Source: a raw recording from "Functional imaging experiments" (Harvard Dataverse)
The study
The authors imaged one mushroom body output neuron type per fly (MBON03, MBON04 or MBON22) in 27 tethered Drosophila, single- or group-housed. Each fly has five 5-min trials: alone, before, during, and 1 h and 2 h after a second fly enters. The collection allows activity to be compared across social situations, with the alone trial as control.

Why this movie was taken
It is trial 3 of 5 ("during") for a group-housed fly (housing inferred from the label "gro"); a second fly has just been let into the arena. The head-fixed adult female stands on an air-supported ball. MBON22 (MBON-calyx) neurites express GCaMP6s and tdTomato. Three panels show one field: top, green, GCaMP6s (calcium); middle, GCaMP6s dF/F, black (0 or less) to pale yellow (1 or more), F0 being each pixel's 20th percentile; bottom, magenta, tdTomato, a calcium-insensitive structural marker. Single two-photon plane, 0.386 µm/pixel, orientation unknown; 300 frames 1.00 s apart (0 to 300.6 s), each the mean of 8 raw frames, rigidly aligned on tdTomato and smoothed; edges filled by reflection. Focal drift, deformation and bleaching are uncorrected, so changes shared with tdTomato may not be calcium. The authors excluded the first minute because of a possible scanning-onset effect. No timed stimulus; walking and encounters are not shown.

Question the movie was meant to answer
Does calcium in MBON22 neurites change during this trial, when and where, and can any change be told apart from changes in tdTomato?

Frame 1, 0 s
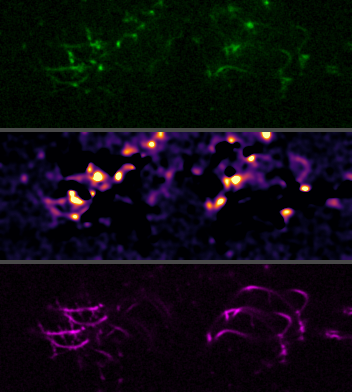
MBON22 is a mushroom body output neuron associated with the calyx, where projection neurons deliver largely olfactory input to Kenyon cells. In other work each hemisphere has one such neuron, with dendrites in the calyx, pedunculus and lateral horn and axon terminals in the crepine of both hemispheres [PMC4273437]; which of these parts is imaged here is not stated. Depolarisation opens voltage-gated channels and synaptic input adds to calcium entry. GCaMP6s reports this with a decay of a second or more, so it shows sustained or summed activity rather than single spikes. The trial asks whether calcium in these neurites changes while a second fly shares the arena.

tdTomato shows fine, side-branched processes on one side and smoother, curved neurites on the other, but many of them appear in two overlapping copies about 9 µm apart, so this averaged second mixes two placements of one arbor and overstates its branching. GCaMP6s follows several neurites but concentrates in patches and puncta, some with little tdTomato counterpart; these may be varicosities, other labelled processes or autofluorescence. Many patches exceed their own 20th-percentile baseline, some reaching a dF/F of 1 or more. Raised calcium is possible. However, high patches lie directly beside zero patches, as expected if the neurites sit differently in the plane here than later, and this falls in the excluded first minute.

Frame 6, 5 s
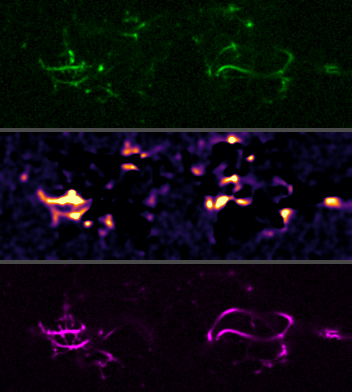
MBON22's arbor appears to jump sideways over these five seconds, but the brain itself probably moved little. tdTomato shows it in one place at 1 to 2 s, in two overlapping copies at 3 s, mostly in a second place at 4 s and only there by 5 s. The two places lie about 9 µm apart in one direction and 6 to 7 µm in the other. At 1 to 2 s the margins are mirror-filled over almost the same distances, which shows that the alignment pushed these images across the field. Undoing that shift leaves about 1 µm for real movement. GCaMP6s moves with tdTomato on both sides, so the high dF/F patches vanish at the first place and appear at the second, and no calcium wave is needed to explain this.

The smooth neurites also form a more continuous loop by 5 s, and tdTomato sharpens there with GCaMP6s, so the plane probably samples a slightly different depth as well. A calcium change could be hidden beneath this, but none can be separated.

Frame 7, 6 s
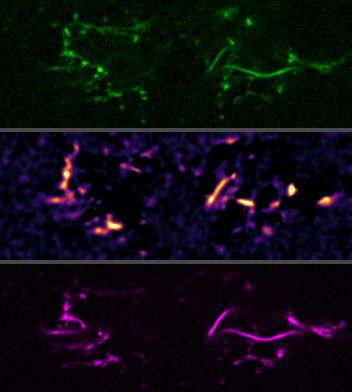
The optical plane now cuts MBON22's arbor at a different depth, so brain movement along the imaging axis, more than activity, explains this one-second change. Neurites cannot regrow this fast, yet in tdTomato the arched part of the loop gives way to a short oblique segment, the lower neurite now runs on to a branched stretch, and a beaded process replaces parallel ones on the finer side. A few puncta stay put, which argues against a simple sideways shift. Walking or abdominal pumping could move the brain like this, but neither is shown.

GCaMP6s follows the same rearrangement. The highest dF/F lies on the beaded process, the oblique segment and a lower cluster, all newly clear or reshaped in tdTomato. Much of the long smooth neurite is bright yet near zero dF/F, so that brightness is probably usual for those pixels. No separate calcium change emerges.

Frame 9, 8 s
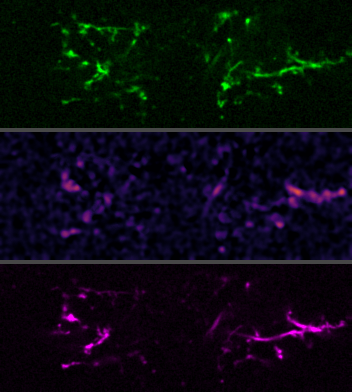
The brain appears to be settling toward the depth at which MBON22's arbor sits for most of the trial, so the falling dF/F reflects less displacement rather than calcium decay. GCaMP6s clearance after activity could lower a signal in one to two seconds, but it would not make the zero-dF/F areas beside the bright neurites rise toward background, as they do here. Most of the change comes by 7 s, with a smaller step to 8 s.

tdTomato moves in parallel: the oblique segment fades in both channels, the beaded process shrinks to a compact swelling, and the branched far stretch becomes brighter and more continuous. That stretch now holds the strongest remaining dF/F, at an intermediate level; a modest calcium rise there is possible, but its tdTomato gain explains it equally well.

A cluster near the oblique segment's lower end is bright in GCaMP6s, weak in tdTomato and low in dF/F, so its brightness is probably usual at this depth, not a response.

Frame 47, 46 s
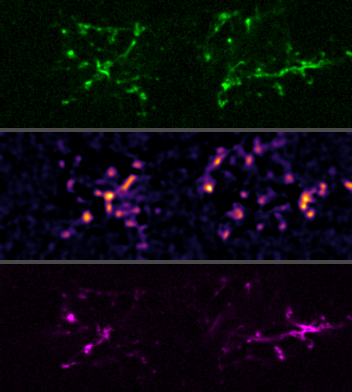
The brain moves MBON22's arbor back and forth around its usual depth, and a separate calcium change probably runs in the neurites richest in tdTomato. Depth explains much of the alternation. The oblique segment and smooth neurite are high at 21 and 40 s, and scattered spots at 27 and 46 s, each time with matching gains in tdTomato. By 46 s small side twigs appear on the branched far stretch. Repeated body movements such as abdominal pumping could cause this, but neither they nor a rhythm is shown.

Depth explains the branched far stretch less well. From about 26 s to 36 s GCaMP6s climbs there, in the small cluster below it and in the finer side's swelling, then eases by 41 s. Between 27 and 33 s the gain is about 40 to 50%, while tdTomato in these structures changes by less than 10%. Calcium entry shared by both sides would fit, although this is still the excluded first minute.

At 46 s a punctum near the arched process and a slanting process on the finer side have high dF/F. They are dim in tdTomato, but it rises there in proportion, as at 27 s, so they have moved into the plane and need no extra calcium.

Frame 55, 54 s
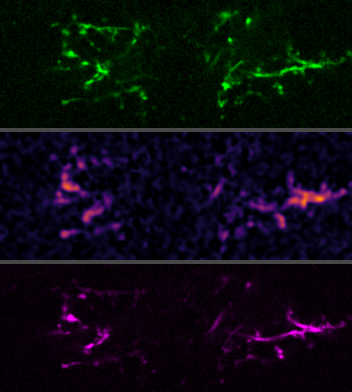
MBON22 shows a brief calcium rise in its tdTomato-rich neurites while the brain moves the arbor through two depths. The punctate map fades by 49 s and is back by 51 s, and tdTomato in the arched-process punctum falls and recovers with it, so that part is displacement. The depth at 51 s matches 46 s closely. Even so, GCaMP6s is about 20 to 25% higher in the branched far stretch, the cluster below it and the swelling, and about a third higher in the finer side's lower process, while tdTomato there is unchanged or slightly lower. The slanting process, at the same depth, does not gain. Calcium entry shared by the tdTomato-rich neurites is therefore more likely than a fuller return to the depth, although this is still the excluded first minute.

By 53 to 54 s the punctum and slanting process have faded. dF/F now traces the branched stretch, the oblique segment and the finer processes, all clearer in tdTomato, so the plane has moved again. Relative to tdTomato, GCaMP6s in the branched stretch has eased only slightly, as slow clearance would allow.

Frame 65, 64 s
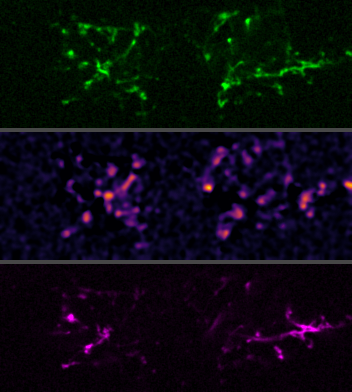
The brain holds MBON22's arbor near one depth until 62 s, then by 64 s carries it to another, so the abrupt change in dF/F is movement rather than a burst of calcium. Up to 62 s, dF/F on the branched far stretch weakens unevenly, with a partial recovery at 59 s. GCaMP6s loses about a fifth there while tdTomato loses less than a tenth, so calcium has probably fallen slightly.

By 64 s the punctate map of 46 to 51 s has returned, including the punctum near the arched process and the slanting process on the finer side. Both are dim in tdTomato, but its signal there rises with GCaMP6s, so their entry into the plane largely accounts for the gain. tdTomato's oblique segment also blurs and side twigs reappear on the branched stretch, while GCaMP6s dims along the smooth neurite, as a depth change predicts. Because the switching continues past the first minute, scanning onset alone cannot explain it.

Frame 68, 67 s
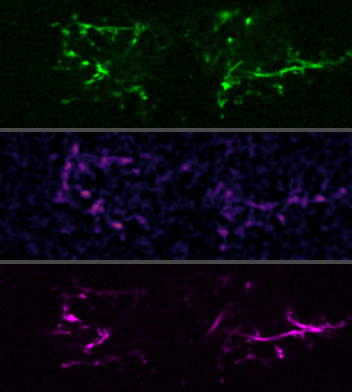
The brain slides MBON22's arbor from one depth to another over about two seconds, so the fading of the punctate map is displacement rather than the end of a calcium burst. The punctum near the arched process and the slanting process on the finer side weaken by 65 s and are nearly lost from dF/F by 66 s, a speed GCaMP6s decay could also produce. Decay would not, however, dim tdTomato in the same processes, lift the zero-dF/F patches around them or sharpen tdTomato's oblique segment, and all of these happen here.

At 66 s dF/F is low on both sides. GCaMP6s in the branched far stretch and the swelling has dropped below its 64 s level although tdTomato there is steady or slightly stronger, so a short fall in calcium probably accompanies the movement. By 67 s a moderate pattern traces the long upper process on the finer side, a few spots below it and the smooth neurite. tdTomato is slightly clearer on the upper process, so depth explains that part. The smooth neurite's tdTomato had already sharpened by 66 s, so its small gain, like the branched stretch's partial recovery, may be calcium.

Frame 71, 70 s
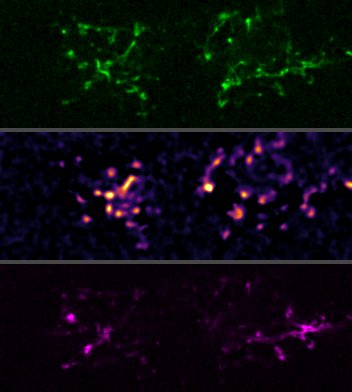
The brain carries MBON22's arbor back to the depth of the punctate map, so the sharp dF/F rise is mostly neurites entering the plane, not a calcium burst. Little changes until 68 s. At 69 s the map appears at partial strength, and by 70 s the slanting process on the finer side and the punctum at the end of the arched process approach or reach a dF/F of 1. The same second brings losses: the smooth neurite dims in both channels and tdTomato's oblique segment fades, which rising calcium would not cause.

The slanting and arched processes now have faint tdTomato counterparts, supporting their entry into focus. Because they are probably out of plane much of the time, their baseline is low, which inflates dF/F. Their tdTomato rises two- to threefold from 68 to 70 s, about as much as GCaMP6s, so no local calcium rise is needed. A tdTomato-bright swelling on the finer side stays in view with dF/F near zero, which argues against an arbor-wide rise.

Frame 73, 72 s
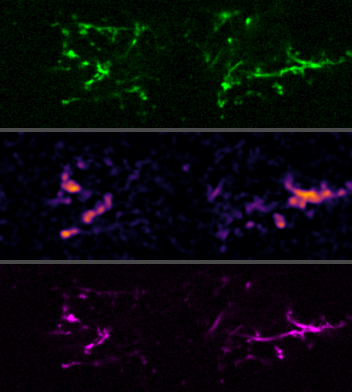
MBON22 now shows a clear calcium rise shared by both sides of the arbor, although the brain is still moving it through the plane. At 71 s the punctate map has fallen to partial strength on both sides, while tdTomato's oblique segment starts to sharpen, so that loss again fits a departing depth.

At 72 s dF/F instead climbs to a fairly high level on the tdTomato-rich structures of both sides: the branched far stretch and the small cluster below it, and the swelling, short branched process and lower process on the finer side. Within this second GCaMP6s gains more than 40% in the branched stretch, cluster and swelling, while tdTomato there gains no more than about 6%, so entry into focus cannot explain most of it. Depolarisation shared by these neurites could produce the rise within a second. The smooth neurite and oblique segment sharpen in both channels, so depth contributes there. One frame cannot show whether the rise lasts.

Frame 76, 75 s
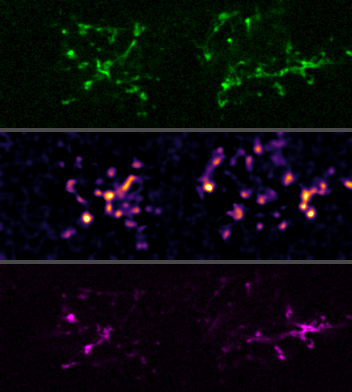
MBON22's calcium stays raised in the tdTomato-rich neurites while the brain carries the arbor to the depth of the punctate map. The 72 s rise lasts two more seconds on both sides. GCaMP6s in the branched far stretch holds near its peak through 74 s and in the finer side's swelling eases only slightly, with steady tdTomato, so shared depolarisation remains the best reading. By 74 s the depth is already drifting, since the oblique segment is fading in tdTomato and the arched-process punctum is emerging.

At 75 s the arched-process punctum, the slanting process and a hooked side twig under the branched stretch have high dF/F. tdTomato strengthens in the first two and newly resolves the twig while the smooth neurite dims in both channels, so this jump is displacement. The depth is almost the same as at 70 s, which allows a direct comparison. The branched stretch and swelling now carry about 50% more GCaMP6s than they did then, with similar tdTomato, so their calcium has fallen from its peak but is still above the 70 s level.

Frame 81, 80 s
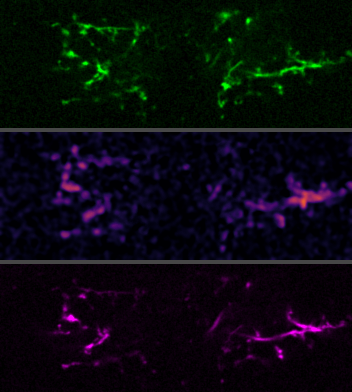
The brain is again sliding MBON22's arbor through the plane over several seconds, while calcium in the branched far stretch stays raised. From 75 to 77 s the arched-process punctum and the slanting process lose dF/F steadily, and by 78 s little of either remains. GCaMP6s decay could match that pace, but tdTomato falls in the same processes, its oblique segment sharpens and the hooked twig disappears, so displacement explains the loss. The rise of the zero-dF/F surroundings is weaker evidence, because background lifts across the whole field in both channels at 77 s.

On the finer side, dF/F is strongest in the lower process at about 77 to 78 s, then extends along the upper process by 79 to 80 s. This could look like calcium spreading, yet tdTomato also reveals the upper process and an extension from the swelling, so the plane is more likely meeting them in turn.

The branched far stretch keeps a moderate dF/F through 80 s. tdTomato becomes brighter and more continuous there, but even relative to tdTomato, GCaMP6s on both sides stays well above its 66 to 70 s level, so sustained calcium is likely. The oblique segment's low dF/F despite strong tdTomato argues against a strong arbor-wide rise.

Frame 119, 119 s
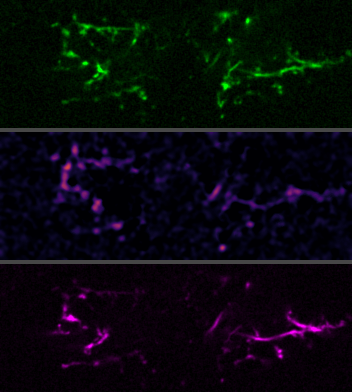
MBON22's tdTomato-rich neurites rise and fall in calcium together on both sides of the arbor. Between 80 and 93 s, GCaMP6s in the branched far stretch, the finer side's swelling and its short branched process falls to a low at about 86 s, then climbs to a peak at about 90 s, while tdTomato keeps nearly the same layout and brightness. Bleaching could not reverse like this, so calcium entry and clearance explain it better than a focus shift.

The signal then declines to about 107 s, with patchier dF/F, and a second shared rise peaks at about 112 s. The brain also moves the arbor: tdTomato's oblique segment is strong at 110 s and blurs by 113 s as a different map appears. The rise begins before this move, so displacement does not account for it.

By 119 s tdTomato closely matches 80 s, yet GCaMP6s is about a quarter dimmer in the branched stretch and swelling, which indicates lower calcium. The oblique segment's dF/F has risen instead, but tdTomato rises there too, so that gain is a slight depth difference. None of these changes can be tied to an encounter.

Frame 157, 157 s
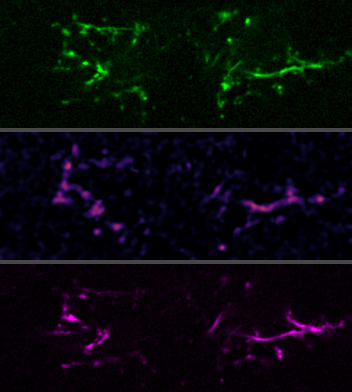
MBON22's neurites now show the strongest evidence so far for calcium that rises and falls across both sides of the arbor. dF/F builds through 125 and 132 s and peaks at about 137 s in the branched far stretch and in the finer side's swelling. It is still partly raised at 141 s, then drops close to zero in both by 144 s. Between 138 and 144 s GCaMP6s loses almost half its brightness there, while tdTomato loses about 5% and keeps its layout, and no punctate map appears, so depth cannot explain it. Shared depolarisation followed by calcium clearance would fit, since GCaMP6s can decay over these two to three seconds. The signal then recovers to about its average level by 147 s, which bleaching could not do.

By 157 s dF/F is highest along the smooth neurite and lower in the branched stretch. tdTomato has brightened along the smooth neurite and oblique segment since 151 s, so this new pattern is mainly depth. Whether both sides belong to one neuron is unknown, and no encounter can be linked to the changes.

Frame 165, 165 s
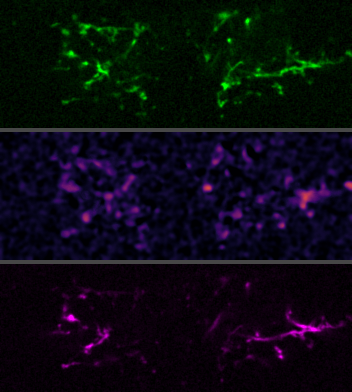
The brain slides MBON22's arbor to another depth, with a modest calcium rise partway through. From 158 to 160 s the smooth neurite loses most of its dF/F, and tdTomato weakens along it and along the oblique segment, so the plane is moving.

Between 160 and 162 s GCaMP6s climbs by about a fifth to a third in the branched stretch and the swelling while tdTomato there is unchanged, then eases by 164 s. Shared calcium entry is the likeliest cause. At the same moment dF/F lifts in the dark areas between neurites, but background rises equally in tdTomato across the whole field and stays up, so that lift is an offset common to both channels rather than calcium outside MBON22. The neurites' own rise remains once the offset is removed.

By 165 s the arched-process punctum stands out in both channels, while the oblique segment and smooth neurite fade in tdTomato, which favours displacement.

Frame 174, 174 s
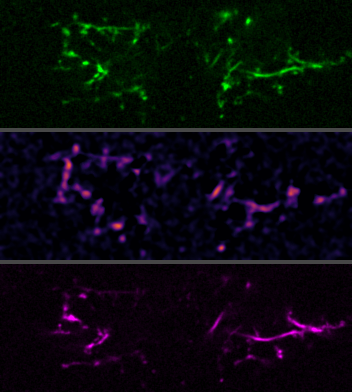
The brain swings MBON22's arbor from the depth of the punctate map toward the opposite end of its range, and calcium in the tdTomato-rich neurites falls at the end of the swing. The slanting process and the arched-process punctum peak in both channels at 166 s and have faded by 168 s. At 169 s dF/F instead outlines the beaded process, the oblique segment and the smooth neurite. This map largely gives way at 171 s to signal in the swelling and branched far stretch, then returns at 173 to 174 s.

tdTomato's oblique segment sharpens, softens and sharpens again in step, and by 174 s the lower process on the finer side is more continuous, so the changing map is displacement rather than activity spreading along the neurites. The branched stretch behaves differently. Between 171 and 174 s it loses nearly 30% of its GCaMP6s, part of it reaching zero dF/F, while tdTomato loses less than 10%. The swelling dims too, by about a fifth, with steady tdTomato. Lower calcium shared by both sides is the better explanation, with a small depth contribution.

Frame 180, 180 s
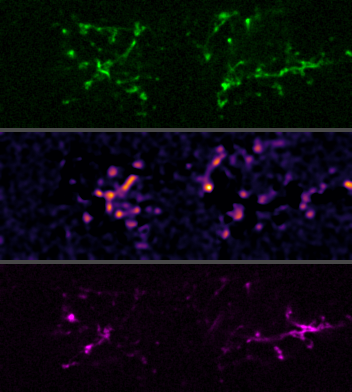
MBON22's calcium sinks to a low level on both sides before the brain carries the arbor within a second to the depth of the punctate map. From 174 to 178 s dF/F weakens along the smooth neurite, oblique segment and beaded process, but tdTomato weakens there too, so the brain is drifting back from the far end of its range. In the branched far stretch and the swelling GCaMP6s also falls, by about 10 to 15%, while tdTomato is steady, which depth does not explain. By 179 s most bright neurites are near baseline, giving no sign of strong activity just before the jump.

At 180 s the slanting process and the arched-process punctum reach high dF/F. tdTomato rises in both about as much as GCaMP6s, its oblique segment blurs, the smooth neurite thins and twigs reappear on the branched stretch, so the jump is displacement. The beaded process shrinks to a compact swelling that stays bright at near-zero dF/F. That argues against an arbor-wide calcium rise, and no local entry is needed in the newly exposed processes.

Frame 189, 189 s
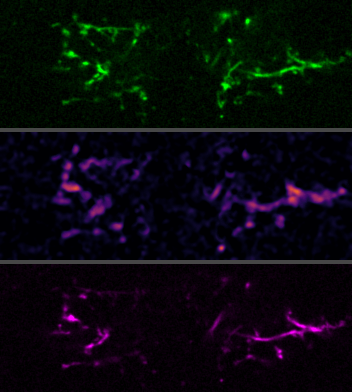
MBON22 leaves its low-calcium state with a clear shared rise at 187 s, although the brain is moving the arbor on either side of it. The punctate map collapses by 181 s, and dF/F stays low to 183 s while tdTomato still shows the branched far stretch strongly, so neurites in view were near baseline. The map then partly returns at 185 to 186 s as tdTomato's oblique segment weakens, which again fits depth.

At 187 s GCaMP6s jumps by about a quarter in the branched stretch and the cluster below it and by about a fifth in the swelling, while tdTomato there changes by less than 10%. Shared calcium entry explains this better than a mixture of depths within one averaged second, because the rise is still present at 188 and 189 s.

By 189 s the punctate map is gone, tdTomato's oblique segment and finer processes are sharper, and the oblique segment gains dF/F, so displacement has resumed. The branched stretch and swelling stay raised through this change of depth, so calcium outlasts the movement there.

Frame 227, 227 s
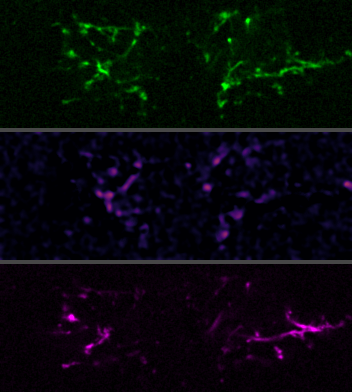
MBON22 shows two shared calcium episodes here, the second with a clear onset and clearance. The first continues from 187 s: GCaMP6s in the branched far stretch and the swelling peaks at about 191 s, stays raised to about 199 s and is back below average by 203 s. At 195 s the smooth neurite falls in tdTomato as well, so depth changes overlap with it.

After drifting depth, dF/F is near baseline almost everywhere at 214 s. From about 217 s it climbs in the branched far stretch, the small cluster below it and, on the finer side, the swelling, short branched process and lower process, and peaks at about 220 s. By 222 s much of the rise has gone, and by 227 s GCaMP6s is about 40% below its 221 s level in the branched stretch and swelling, while tdTomato there changes by about 6% at most. Shared depolarisation followed by clearance would fit, as at 137 s, and bleaching could not reverse this way. Weak spots of dF/F remain at 227 s in the slanting and arched processes, which follow depth rather than this rise.

Other changes look like displacement: at 208 s dF/F outlines the oblique segment and beaded process while tdTomato sharpens there. No encounter can be linked to any of them.

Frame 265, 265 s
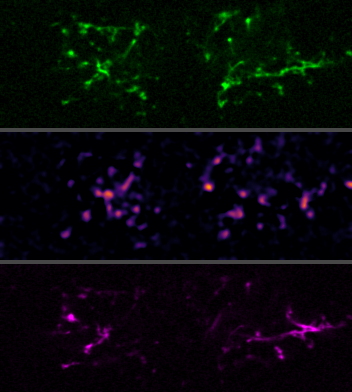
MBON22's tdTomato-rich neurites enter their longest low-calcium period, then recover sharply before the brain carries the arbor toward the depth of the punctate map. From 227 s to about 252 s GCaMP6s in the branched far stretch and swelling sinks to roughly a third below its average level, lowest near 250 s, while tdTomato there loses less than a tenth. A quiet period lasting over twenty seconds is more likely than a focus shift, because the arbor keeps wobbling in depth during it. Background is raised across the whole field in both channels from 232 to 259 s, so the faint haze in dF/F is an offset, not activity. The finer side's upper process stands out weakly at 240 to 246 s, with little real GCaMP6s gain.

From 253 s GCaMP6s climbs on both sides and peaks at about 262 s, well above its 252 s level with similar tdTomato, so calcium has probably entered again. It has eased by 265 s. At 265 s the arched-process punctum and slanting process are brighter in both channels, while tdTomato's oblique segment fades and the hooked twig becomes clearer, so that change is displacement. The wider zero-dF/F patches partly reflect the end of the background offset.

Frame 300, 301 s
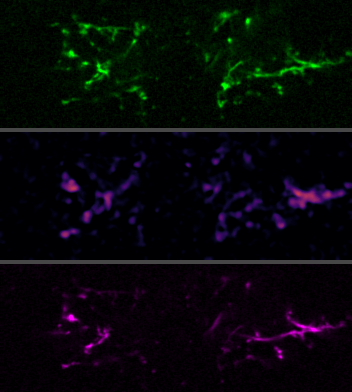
MBON22's tdTomato-rich neurites rise twice more in calcium, although the brain keeps moving the arbor between depths. The punctate map fades by 277 s, and GCaMP6s in the branched far stretch and swelling stays low to 284 s, when weak dF/F follows the finer side's upper process. At 289 s GCaMP6s rises by about 40 to 50% in the branched stretch, the cluster below it and the swelling, and also in the lower process. tdTomato in the stretch, cluster and swelling gains at most 8%, so calcium entry shared by both sides is likely.

At 295 s the punctate map returns strongly in both channels, with tdTomato's oblique segment fading, so that peak is displacement. dF/F also lifts between neurites, but background rises in tdTomato too, so this is an offset common to both channels rather than calcium outside MBON22. Relative to tdTomato, the branched stretch and swelling have fallen by 295 s to near their average.

By 300 to 301 s the same structures are raised again, about as strongly as at 289 s, which makes this a second rise rather than one that persisted. The trial thus shows intermittent calcium changes in these neurites, none linked to an encounter.

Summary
MBON22 is a mushroom body output neuron associated with the calyx; each hemisphere has one, with terminals in the crepine of both hemispheres [PMC4273437]. Calcium entering during depolarisation brightens GCaMP6s, while tdTomato reports only which neurites lie in the plane. Two processes set the signal here. First, the brain moved. The sideways jump at 1 to 5 s came from the alignment, but from 5 to 8 s the plane shifted in depth, and it then wobbled to the end. At one end of this range the slanting and arched processes appeared (69 to 70, 75, 166, 180, 265 and 295 s); toward the other, the oblique segment sharpened (169 and 174 s).

Second, calcium probably changed in the tdTomato-rich neurites. The branched far stretch, the cluster below it and the finer side's swelling rose and fell together over seconds to tens of seconds while tdTomato there changed little: rises at 72 to 74, 90, 112, 137, 187 to 199, 220, 262, 289 and 300 s, lows at 66 to 70, 119, 144 and 174 to 183 s, and a long quiet period from 227 to 252 s.

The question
The movie answers most of it. After the first minute, tdTomato predicts about 95% of the variation in the slanting and arched processes, so their abrupt dF/F jumps are displacement. It predicts only about 40% in the branched stretch, cluster and swelling. What remains moves almost identically on the two sides and is absent from the slanting and arched processes, so a change in laser power or depth is unlikely and calcium is the best explanation. The clearest cases are 71 to 72 s, 138 to 144 s and 214 to 227 s, when GCaMP6s changed by roughly 40% and tdTomato by about 6% or less. Separate steps in background, equal in both channels across the field (for example 162 to 172, 232 to 259 and 293 to 296 s), are offsets, not calcium.

The changes cannot be tied to the second fly. The same fly showed shared fluctuations of similar size when alone and larger ones before the second fly entered. One fly, one plane and no record of encounters cannot show an effect of company.

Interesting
First, tdTomato-rich neurites on opposite sides of the field share one calcium signal. If the field includes the crepine, each neuron's terminals would reach both sides, and one axon could carry the same activity to both. Confidence is high that the signal is shared, low on the anatomy. Single-cell labelling with volume imaging would test it.

Second, the brain revisits similar depths, sometimes within a second and sometimes drifting. This could reflect posture, walking or abdominal movement. I am fairly sure of the displacement but not of its cause. Filming the body and ball would test it, and show whether the calcium episodes follow behaviour.

Third, some processes, such as the finer side's upper process and the cluster below the oblique segment, are bright in GCaMP6s but weak in tdTomato and do not follow the shared signal. In the alone trial such processes varied together on both sides, independently of the tdTomato-rich ones, which argues against autofluorescence. They could belong to the second MBON22, with a different balance of reporters, or to another labelled cell. Confidence is low. Labelling one neuron at a time would separate these.

